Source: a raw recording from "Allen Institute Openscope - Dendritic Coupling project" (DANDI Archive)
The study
Awake head-fixed mice, free to run on a wheel, watched a screen while two depths of visual cortex were imaged together by dual-beam two-photon mesoscope. Mice were habituated to Gabor-patch sequences and natural movies, whose patterns were violated in later sessions. The project asks whether coupling between apical dendrites and somata depends on how well visual input matches predictions.

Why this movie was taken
It is one of many recordings, not chosen for what it shows, and may be uneventful. Female mouse 655042 (Cux2-CreERT2;Camk2a-tTA;Ai93, 94 days old), primary visual cortex; GCaMP6f in layer 2/3 pyramidal neurons brightens when calcium rises with activity. Left panel: nominal depth 32 µm; right: 93 µm; both aimed at apical dendrites and may include upper somata. Bright cells may ghost at the same spot in the other panel (crosstalk). Blank screen 0-9.9 s, then regular 'rotate' Gabor sequences to 50.1 s (four 0.3 s images, 0.3 s blank, every 1.5 s), without violations. Mean running speed per 2.5 s ranges from 10 to 54 cm/s. The data were motion-corrected and denoised; 3 raw frames (9.5 Hz) are averaged per frame, about 0.3 s, so single images are barely resolved. Contrast is fixed but separate per panel. Scale not recorded; orientation may be rotated or mirrored.

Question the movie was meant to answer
How does calcium signal in each plane behave over time during blank screen, Gabor sequences and running?

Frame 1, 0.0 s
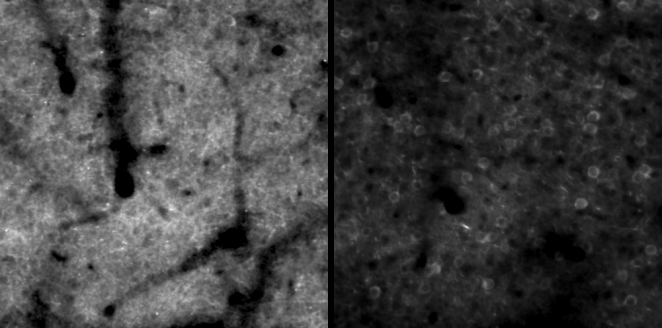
Layer 2/3 pyramidal neurons of mouse visual cortex carry GCaMP6f here, sampled at two depths of the same tissue. Near the surface, their apical tufts branch and intermingle into a dense felt, with tiny bright puncta and short segments that are probably spines, or dendrites and axons cut by the plane. Blood vessels exclude the indicator and run through this felt as dark trunks and branches; the smaller dark spots are probably capillaries in cross-section or unlabelled layer 1 cells. In the deeper plane, pyramidal somata appear as rings because GCaMP fills cytoplasm but is largely kept out of the nucleus, so this "dendritic" plane already reaches upper layer 2.

In such neurons, tufts collect feedback and modulatory input while basal dendrites receive much of the sensory drive; spikes and dendritic events let calcium in, and GCaMP reports it with a decay of several hundred milliseconds. The coming Gabor sequences probe how both compartments respond to predictable input while running changes arousal.

For now the screen is blank. Most somata are dim rings, a few are brighter, and one short process beside a vessel is brightest, possibly an active dendrite. One frame cannot separate activity from indicator expression, and separate contrast prevents comparing planes.

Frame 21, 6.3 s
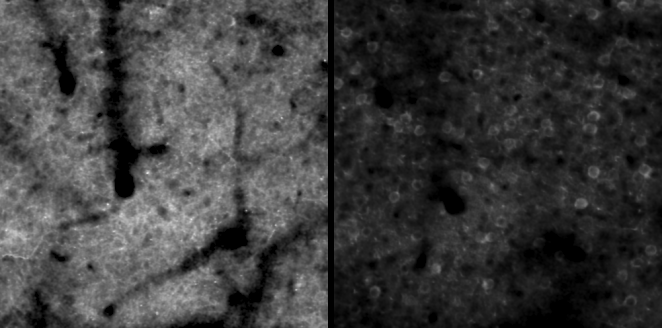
With the screen still blank, a few layer 2/3 neurons fire in brief, staggered bouts while most stay quiet. In the deeper plane, three somata, one of them beside a vessel, flare by 1.9 s and lose most of their signal over the next second or so; a fourth blinks at 2.5 s. A fifth jumps at 2.8 s, peaks at 3.2 s with its proximal dendrites lit, and is near baseline by 5.4 s. A burst of spikes, carried into the dendrites by backpropagation, probably drives this calcium entry; the slower fall reflects calcium clearance and GCaMP unbinding.

Near the surface, a branched process beside a vessel junction and several short segments light at 2.8 s, together with the fifth soma, and have largely faded by 3.5 s; a different thin process begins to light at 6.3 s. The shared onset makes that soma and these branches candidates for one cell, but one match does not prove coupling, and the faint spot directly over the active soma is probably crosstalk. The bright deep process seen at the start faded within a second, supporting activity rather than high expression.

These events are not image-evoked. They come while the mouse runs at only 13-20 cm/s, and little fires once it reaches 54 cm/s after 5 s, so fast running does not drive them.

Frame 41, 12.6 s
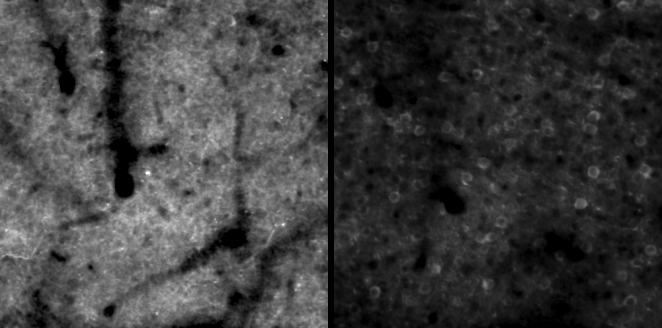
Crossing from blank screen into the Gabor sequences at 9.9 s does not visibly recruit the layer 2/3 population: most deeper somata stay near their earlier levels, and neuropil in neither plane brightens as a whole. This fits sparse, selective firing, though weak responses could be lost in averaging. The mouse runs at about 50 cm/s across the transition, so sequences arriving during fast running were not enough to drive the tissue.

Activity is clearest in a few superficial processes. The thin process lit at 6.3 s stays bright from 6.6 to 7.3 s, fades by about 8 s, then relights more weakly at 11.7 s, so it carries repeated calcium events, either backpropagating spikes or local dendritic ones. The branched process that was active around 3 s stays silent; a separate straight segment and two puncta near it are faintly brighter by 9.5 s, still during the blank.

At 12.6 s a compact spot newly brightens beside the large vessel's end, possibly a dendrite in cross-section. A small, crescent-shaped deep profile flares at the same moment, offset to one side. The offset argues against crosstalk; the two could be one cell's soma and its slanting dendrite, or coincidence.

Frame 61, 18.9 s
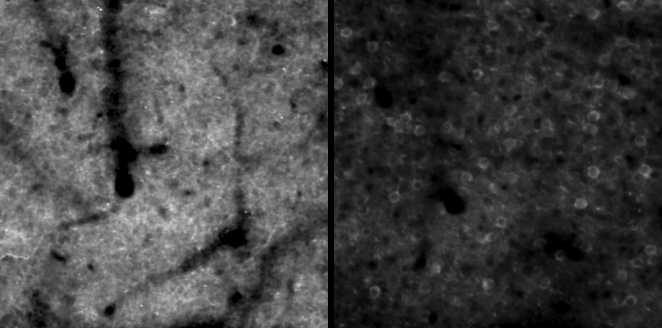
Superficial processes and deeper somata keep producing brief, separate calcium events, while the population shows no shared rise over about four Gabor sequences. A thin, kinked process at the field's edge, probably the repeatedly active one described earlier, brightens along its whole visible length at 15.8 s and is nearly back to its prior level by 16.7 s. Such spread suggests a backpropagating burst or a regenerative dendritic event rather than input to one spine, though slow sampling hides where it began. Meanwhile the compact spot beside the large vessel has mostly faded by 13.6 s.

In the deeper plane, one soma brightens from 16.1 s, peaks by 16.7 s and subsides by 18.0 s. Another, beside a vessel, lights up at 17.0 s and holds its signal until about 18.3 s before weakening. These probably reflect short spike bursts. Without matching repeats at each sequence, the events fit sparse firing better than strong stimulus locking; selective visual responses or running influences remain possible, and soma-to-dendrite coupling cannot be assigned.

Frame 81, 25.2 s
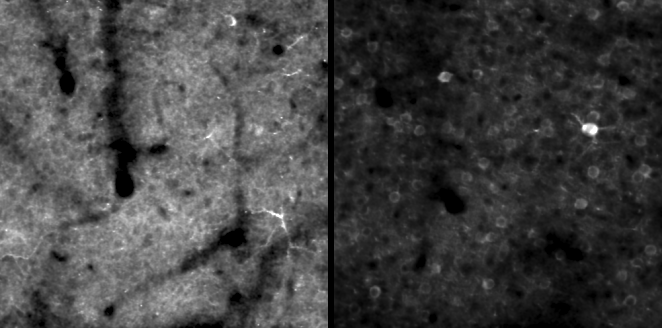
A few layer 2/3 neurons and superficial processes become active close together, against an otherwise stable population. Before this, little fires apart from the kinked edge process at 19.5 and 23.3 s. In the deeper plane, one soma is bright from 24.3 s and fading at 25.2 s, whereas a second is half-bright at 24.3 s, near its peak by 24.6 s and still there at 25.2 s, with several proximal dendrites lit. GCaMP6f rises faster than this, so the second cell probably kept firing or burst again, and backpropagating spikes probably carried calcium into its dendrites.

Near the surface, the branched process beside the vessel junction is barely visible before 24 s, lights along several branches at 24.6 s and peaks at 24.9 s, consistent with a regenerative dendritic event or a backpropagating burst. It is the process that lit with this same deep soma at 2.8 s, so the two are now a better candidate for one cell and its tuft, though two coincidences are not proof. Other processes and a crescent-shaped profile, possibly a shallow soma, also brighten, while the faint spot directly above the brightest soma is probably crosstalk.

The mouse slows to about 12 cm/s from 22.5 s, so fast running does not explain this cluster; chance or a quieter state could. One cluster after many sequences does not show stimulus locking.

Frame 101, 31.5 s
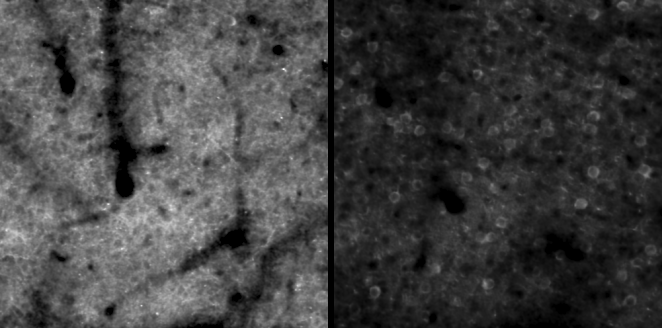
The cluster of activity winds down over two to three seconds and most of the population falls quiet, although the regular Gabor sequences continue. The strongest deep soma stays bright with lit dendrites at 26.2 s, then is almost a dim ring again by 27.4 s. Its firing therefore probably continued to around 26 s before calcium clearance and GCaMP unbinding took over. The return of the ring supports a transient burst in a cell that still excludes indicator from its nucleus. The soma that was fading at 25.2 s fires again at 25.5 s, together with one near the field's edge, and both have dimmed by 26.2 s.

A few brief events trail behind: another deep soma flares at 26.2 s, then a short deep process and a thin superficial process light at 27.4 s and are gone by 28.4 s. The branched superficial process fades too.

From 28.4 s there is little beyond a short surface segment that lights by 30.6 s and persists. The mouse has sped up to about 50 cm/s from 27.5 s, so this quiet, like the earlier one, coincides with fast running. The brightest soma does not visibly refire with later sequences, weakening simple stimulus locking.

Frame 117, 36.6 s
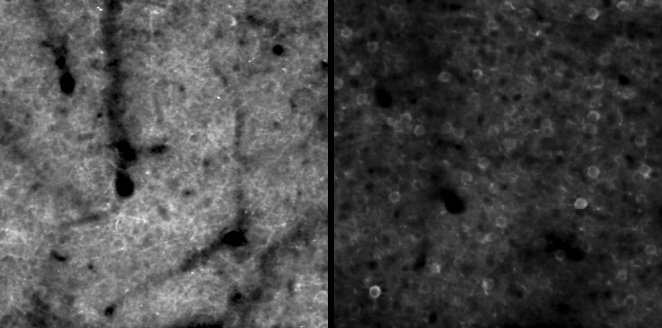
Sparse, asynchronous calcium events resume after the quiet spell. Near the surface, the kinked process at the field's edge, apparently the one active at 15.8 s, lights along its length at 34.0 s, again at 34.7 s, and has mostly faded by 35.0 s. The compact spot beside the large vessel's end then flares again at 35.0 s and decays over the next second or so. The deep, crescent-shaped profile near a vessel brightens at the same time, offset to one side, as it did at 12.6 s. The offset argues against crosstalk, and the repeat makes a soma and its slanting apical dendrite more plausible, though two coincidences do not establish it.

Two deep somata brighten modestly by 35.6 s, one of them still bright at 36.6 s, when another also flares, probably through separate spike bursts.

Several fine superficial processes also appear at 36.6 s. The vessel outlines had already been changing gradually since about 33 s, as the focal plane slid slightly in depth, so part of this could be new dendrites entering focus; but little of the change falls in this last step, so some of it is probably calcium. Over the same seconds the mouse slows from about 43 to 22 cm/s.

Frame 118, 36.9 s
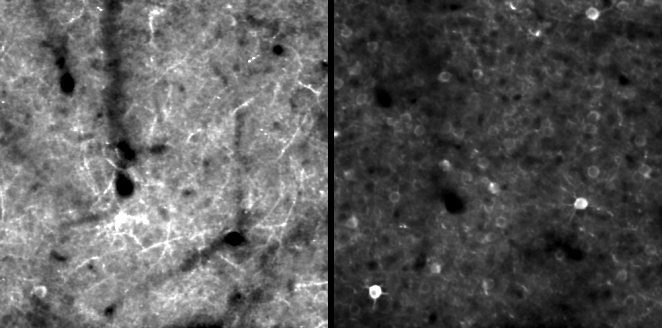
Many superficial processes become active almost together, the broadest event so far. Within one 0.3 s step, branched and long processes across the surface plane brighten sharply, most strongly the cluster below the vessel junction. Vessel outlines barely change, so the fine processes seen at 36.6 s were probably, at least in part, this calcium event beginning.

The deeper plane joins in the same step. Its neuropil, the mesh of dendrites and axons between the somata, brightens across the field by about as much as the surface neuropil, while vessel interiors stay comparatively dark, so this is neither a light leak nor mere crosstalk. Against that rise only some somata burst: the two already active become much brighter and light their proximal dendrites, one near the field's edge flares, a few others follow, and most somata show little of their own.

Such fast rises along whole branches suggest backpropagating bursts or regenerative dendritic events in many neurons, with many parent somata probably deeper or outside the field. The ring directly above one bright soma is probably crosstalk.

The rise falls at a nominal sequence onset, so visual drive is possible, although the earlier sequences evoked nothing comparable. The mouse has slowed to about 22 cm/s, so fast running is not the trigger; feedback or a state change could recruit these tufts together.

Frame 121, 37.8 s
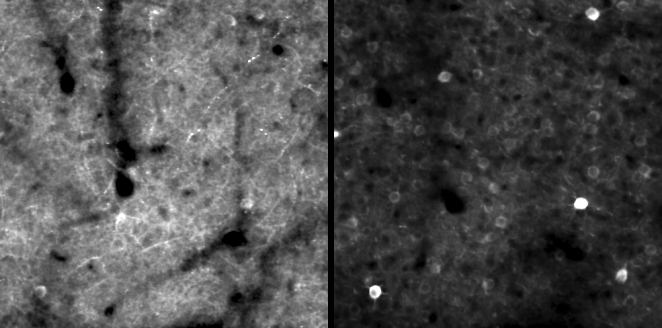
The shared event peaks and collapses within about half a second, while somatic calcium outlasts it. At 37.2 s, more surface branches join in and those already lit brighten. By 37.5 s most have dimmed sharply, and by 37.8 s little remains beyond the compact core of the cluster below the vessel junction and a few fine processes. The deeper neuropil rises and falls in step, so the event spans both depths. Thin dendrites probably clear calcium faster because of their high surface-to-volume ratio, so this looks like one brief, synchronous burst rather than sustained tuft firing. The main vessel outlines hold steady, which favours calcium over a focus shift.

Among deeper cells, one soma and its radiating dendrites peak around 37.2 s; the dendrites then dim while the soma stays bright, although saturation may hide its decline. A neighbour flares at 37.2 s and fades by 37.5 s, whereas two others brighten only as the tufts subside. Individual somata thus overlap the volley loosely in time, without establishing coupling. The fading surface ring above the brightest soma is probably crosstalk.

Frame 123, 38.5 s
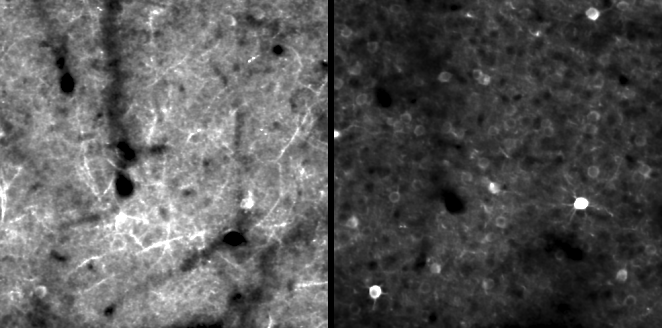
A second shared volley recruits the superficial dendrites only about a second after the first collapsed, so my reading of one brief burst was incomplete. Calcium stays low through 38.1 s, then by 38.5 s processes across the surface plane brighten together, including the cluster below the vessel junction and its long, straight branches. The vessel outlines stay fixed, which favours renewed calcium entry over a focus shift.

The deeper neuropil rises with it, and the deeper somata again differ. The brightest dims at 38.1 s, then recovers with its dendrites relit, so it probably burst again. The bright soma near the field's corner shows its proximal dendrites more clearly, and a third soma and two short processes flare, while two others fade. This selectivity argues against a global brightness change. The surface ring above the brightest soma follows it, as crosstalk would.

The two volleys are separated by roughly the 1.5 s sequence period, which makes visual drive worth considering, though two events cannot establish it. The mouse has slowed further, to about 16 cm/s, so heightened running is an unlikely gate.

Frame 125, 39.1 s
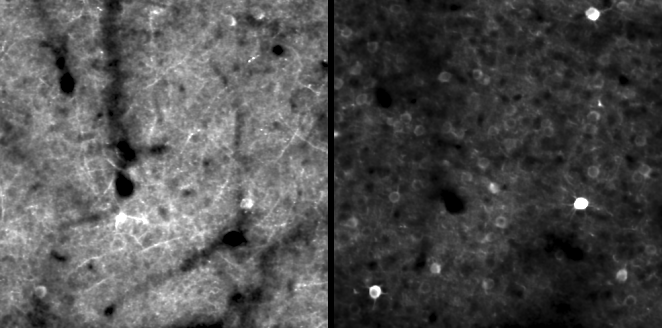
The second superficial volley ends as the first did: most processes hold near their peak at 38.8 s, then dim sharply together by 39.1 s. Only the compact core below the vessel junction, with its short branch, stays strongly lit. It may be a thicker dendrite that clears calcium more slowly, or one still active. The repeated rise and fall of the same branches, with vessel outlines steady, strengthens the case for two short bouts of calcium entry rather than focus shifts.

The deeper somata again outlast the tufts. The brightest stays near saturation while its dendrites fade, as expected if thin processes clear calcium first. A soma near the large vessel peaks at 38.8 s and falls by 39.1 s, whereas the one at the field's edge stays bright, with a process attached; its faint surface counterpart is probably crosstalk. A small deep spot newly lights at 39.1 s, so individual cells keep their own timing within the shared episode.

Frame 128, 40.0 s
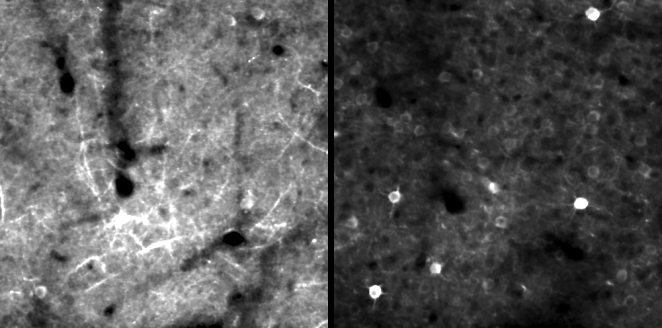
A third shared volley recruits the superficial tufts, about as strong as the second. Calcium falls further by 39.4 s, when even the compact core below the vessel junction dims. That core and its neighbouring branches relight by 39.7 s, and by 40.0 s the whole cluster, a long process beside the large vessel and branches elsewhere brighten together. Steady vessel outlines again favour calcium entry, probably backpropagating bursts or regenerative tuft events.

The deeper neuropil pulses with them, and different deep somata join: one beside the large vessel goes from a dim ring to bright with lit dendrites within 0.3 s, its neighbour across the vessel reignites, and two others strengthen from 39.7 s. The soma at the field's edge dims at 39.4 s and reignites by 40.0 s, whereas one nearer the corner keeps fading. The brightest soma looks steady, but its probable crosstalk ring above weakens, so saturation may hide a decline.

Three volleys about 1.5 s apart, each peaking just after a nominal sequence onset, strengthen the case for sequence-paced input. Why earlier sequences evoked nothing similar is unclear; an internal rhythm remains possible, and the mouse's slow running makes locomotor gating unlikely.

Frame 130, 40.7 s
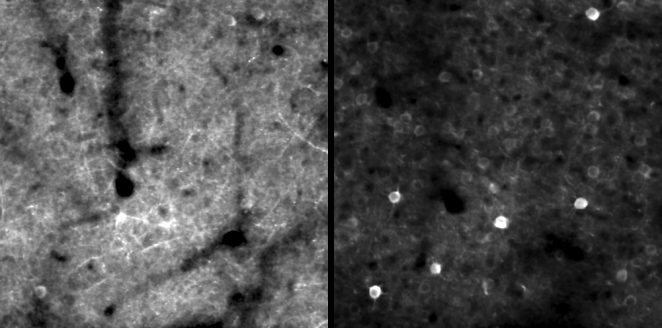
The third volley subsides over about 0.6 s, and somatic calcium again outlasts the tufts. The long branches beside the large vessel and below its junction weaken by 40.3 s and are faint by 40.7 s, leaving the compact core, so the tufts again show a short bout of calcium entry followed by clearance. A small hooked process lights only at 40.3 s, so not every branch follows the shared timing.

In the deeper plane, a soma that was a dim ring flares by 40.3 s with its dendrites lit, probably from a spike burst; by 40.7 s its dendrites have dimmed while it stays bright. The surface spot brightening directly above it is probably crosstalk, not a tuft outlasting the volley. Its neighbour fades to near baseline. The previously brightest soma now visibly dims towards a ring, supporting the decline I suspected was hidden by saturation. Somatic bursts therefore overlap the volleys but with individual delays, which does not establish coupling.

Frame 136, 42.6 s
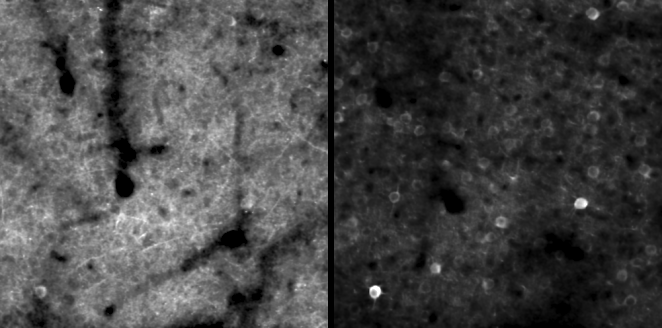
A fourth shared volley passes through the superficial tufts, weaker than the third and confined mainly to the cluster below the vessel junction. Its branches fade by 41.0 s, begin relighting at 41.3 s, peak at 41.6 s and have largely dimmed by 41.9 s, with a matching small pulse in the deeper neuropil. Like earlier volleys, it peaks about 1.5 s after the last and shortly after a nominal sequence onset, strengthening the case for sequence-paced input. The smaller response could reflect adaptation or falling excitability. Loss of running does not explain it, because the mouse speeds up from about 16 to 38 cm/s around 40 s.

Among deeper somata, one rebrightens by 41.3 s and flares with radiating dendrites at 41.6 s. Its dendrites have faded by 42.2 s while the soma stays bright, as expected from a spike burst followed by faster clearance in thin processes; the surface spot above it is probably crosstalk. Another soma and a compact spot flare briefly at 41.6 s, whereas both somata flanking the large vessel return to dim rings, so most cell bodies sit this volley out.

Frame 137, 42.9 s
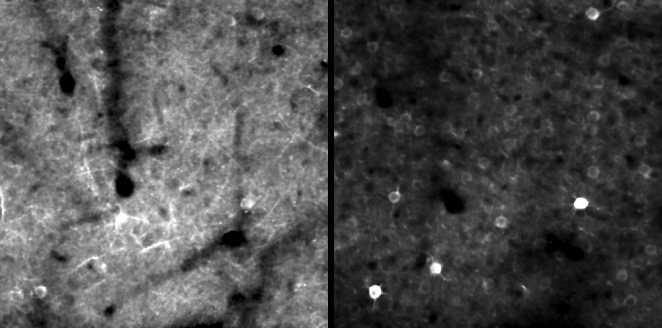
A fifth shared volley recruits the superficial tufts, broader and stronger than the fourth, though still short of the first three. Response size therefore varies from sequence to sequence rather than declining smoothly. Within one 0.3 s step, the core below the vessel junction and its branches flare, along with long processes beside the vessel and others toward the field's edges, and the deeper neuropil brightens too. Vessel outlines hold steady, again favouring calcium entry through backpropagating bursts or regenerative tuft events.

In the deeper plane, one half-bright soma flares with its dendrites lit, an already bright one intensifies, and a ring near the large vessel brightens with a process attached. Most other somata stay dim. The surface spots above the brightest somata are probably crosstalk.

The roughly 1.5 s spacing persists, strengthening the link to the sequences. The rise first shows in the frame that contains a nominal onset, which fits an evoked response, but the timing is too coarse to exclude anticipation or an internal rhythm.

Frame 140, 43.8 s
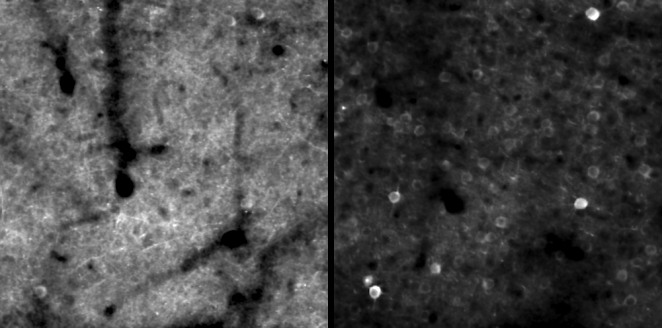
The fifth volley reaches its widest extent and then collapses within about half a second. At 43.2 s the superficial tufts recruit further processes beside the vessel junction and toward the field's edges; by 43.5 s most have dimmed sharply, and by 43.8 s even the compact core is nearly gone. On the nominal timing, later images of the sequence are still appearing, so the tufts probably respond around sequence onset, or anticipate it, rather than to every image.

Deeper somata keep separate schedules. The one near the large vessel flares at 43.2 s with its dendrites lit, probably from a spike burst, then declines; the matching surface spot is probably crosstalk. Another soma is already fading at 43.2 s, while a small profile beside the bright lower-layer cell lights only at 43.5 s, as the tufts subside. The soma at the field's edge stays bright. This again shows loose overlap rather than demonstrated coupling.

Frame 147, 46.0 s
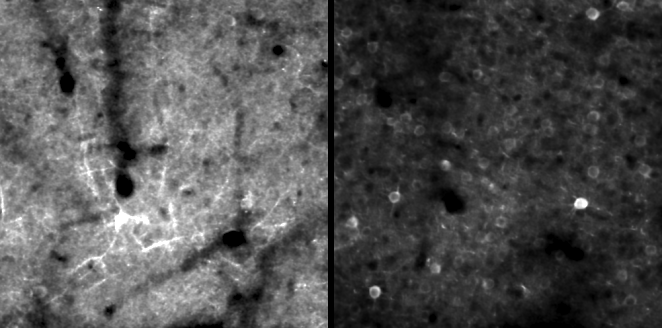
Two more shared volleys pass through the superficial tufts, a small sixth and a broad seventh, recruiting different branches. In the sixth, by 44.4 s, the compact core flares with one long branch, a process above the vessel's side branch and another at the field's edge; most of this has faded by 45.4 s. The seventh begins in the core and its side branch at 45.7 s, then spreads by 46.0 s to several long branches, while the process above the side branch stays quiet. Separate neurons, or branch-specific dendritic events, probably share a common timing signal.

The roughly 1.5 s rhythm now spans seven volleys and stays near nominal sequence onsets, strengthening sequence pacing. The core's slight lead at 45.7 s is too coarsely timed to prove anticipation.

Deep somata also split: one beside the vessel peaks at 44.8 s and fades, whereas another dims, then flares with dendrites at 46.0 s; the surface spot above it is probably crosstalk. The field-edge soma gradually dims through both volleys.

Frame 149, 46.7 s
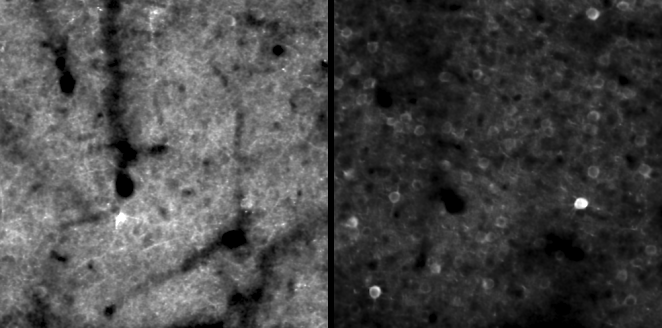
The seventh volley ends with calcium leaving most superficial branches within about 0.6 s, while the compact core stays bright longest. Branches beside the vessel junction and the long branches below it dim at similar rates, losing most of their rise by 46.7 s, so the movie does not show clearance ordered by thickness among them. By then only the core remains strong, with traces of its branches. Several branches converge on this core, so it is probably the trunk or branch point of one neuron's tuft, where a lower surface-to-volume ratio could slow clearance; it also saturates the display at the peak, which exaggerates how long it seems to last. A single cell may supply much of the cluster below the junction, though not the distant processes.

In the deeper plane, the neuropil sinks with the tufts, one soma beside the large vessel and another nearby fade back to dim rings by 46.7 s. The brightest soma looks steady through 46.3 s, but its probable crosstalk spot above peaks at 46.3 s and weakens by 46.7 s, suggesting a later peak than the tufts', with the decline partly hidden by saturation. A small deep profile and a surface patch above the side branch brighten only as the volley subsides, so not all activity follows its timing.

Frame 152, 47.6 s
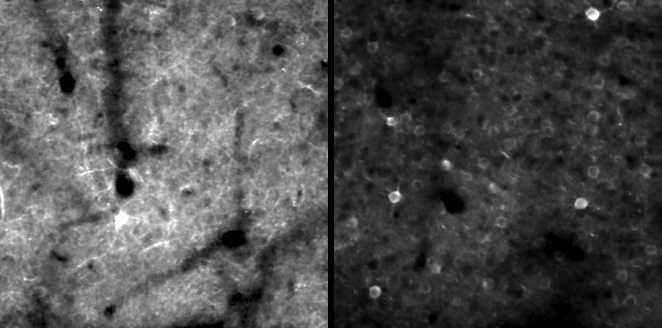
An eighth shared volley recruits the superficial tufts, again about 1.5 s after the last and near a nominal sequence onset. The compact core dims further by 47.0 s, then relights at 47.3 s with a branched process beside the vessel junction and another at the field's edge. By 47.6 s these strengthen and further processes join across the plane, while vessel outlines hold steady. The core led the wider spread in the seventh volley too; this could reflect anticipation, but both first rises fall in frames that contain the nominal onset, so 0.3 s averaging cannot show it.

The deep participants change again. The previously brightest soma falls from near saturation by 47.0 s and has not refired by 47.6 s, and its surface ring fades with it, as crosstalk would. Instead, the soma near the field's edge flares with its dendrites lit, one beside the large vessel goes from ring to bright, and two smaller profiles ignite, all by 47.6 s. Shared timing thus seems to recruit varying subsets of neurons, perhaps because each cell's excitability differs from sequence to sequence.

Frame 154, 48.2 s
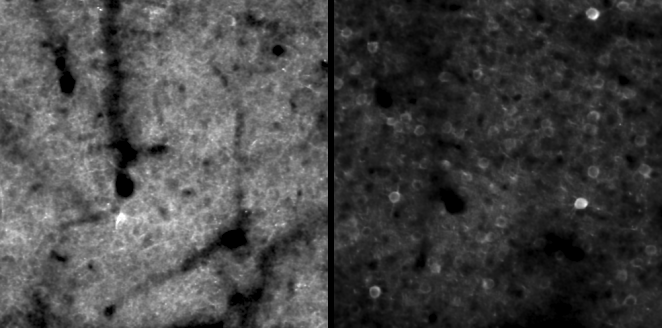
The eighth volley collapses as quickly as earlier ones, with the tuft branches dimming before their core. By 47.9 s the branched process beside the vessel junction, the process at the field's edge and the long distal branches have dimmed sharply, while the compact core stays bright; by 48.2 s the core has also shrunk and weakened. The tissue and vessel outlines stay in the same plane throughout, so the whole drop reflects calcium clearance rather than a focus shift. On nominal timing, sequence images are still appearing, so the tufts again do not follow every image.

In the deeper plane, two small profiles beside the vessels lose much of their signal by 47.9 s, and a soma beside the large vessel returns towards a ring by 48.2 s. The soma that dominated earlier volleys, only moderately bright during this one, intensifies at 47.9 s and is already weaker at 48.2 s, so it fires late rather than staying silent. The soma near the field's edge fades slowly. Somatic timing therefore still varies from cell to cell.

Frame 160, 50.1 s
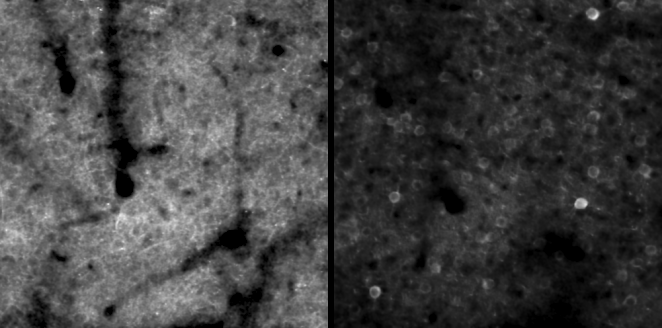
A ninth shared volley recruits the superficial tufts and then clears, again close to a nominal sequence onset at 48.9 s. The core, one long branch below the vessel junction and the branched process beside it all begin to brighten at 48.9 s, so the core does not lead here, which weakens my hint of anticipation. By 49.2 s the activity spreads across the plane, with a small pulse in the deeper neuropil; by 49.5 s the fine branches have mostly faded, and by 50.1 s even the core is nearly at baseline.

Deep somata burst in turn: one peaks at 48.9 s, two flare at 49.2 s, one with lit dendrites, and another reaches near saturation at 49.5 s as the tufts subside; the surface spot above it is probably crosstalk.

Nine volleys average about 1.5 s apart and peak within about 0.3-0.4 s of sequence onsets, which fits sequence pacing. Running does not obviously gate them: they began as the mouse slowed to 16-22 cm/s and shrank overall while it ran at 28-38 cm/s. Why the earlier sequences evoked nothing similar is therefore open. Without a return to blank screen, an internal rhythm remains possible, and soma-to-tuft coupling remains unproven.

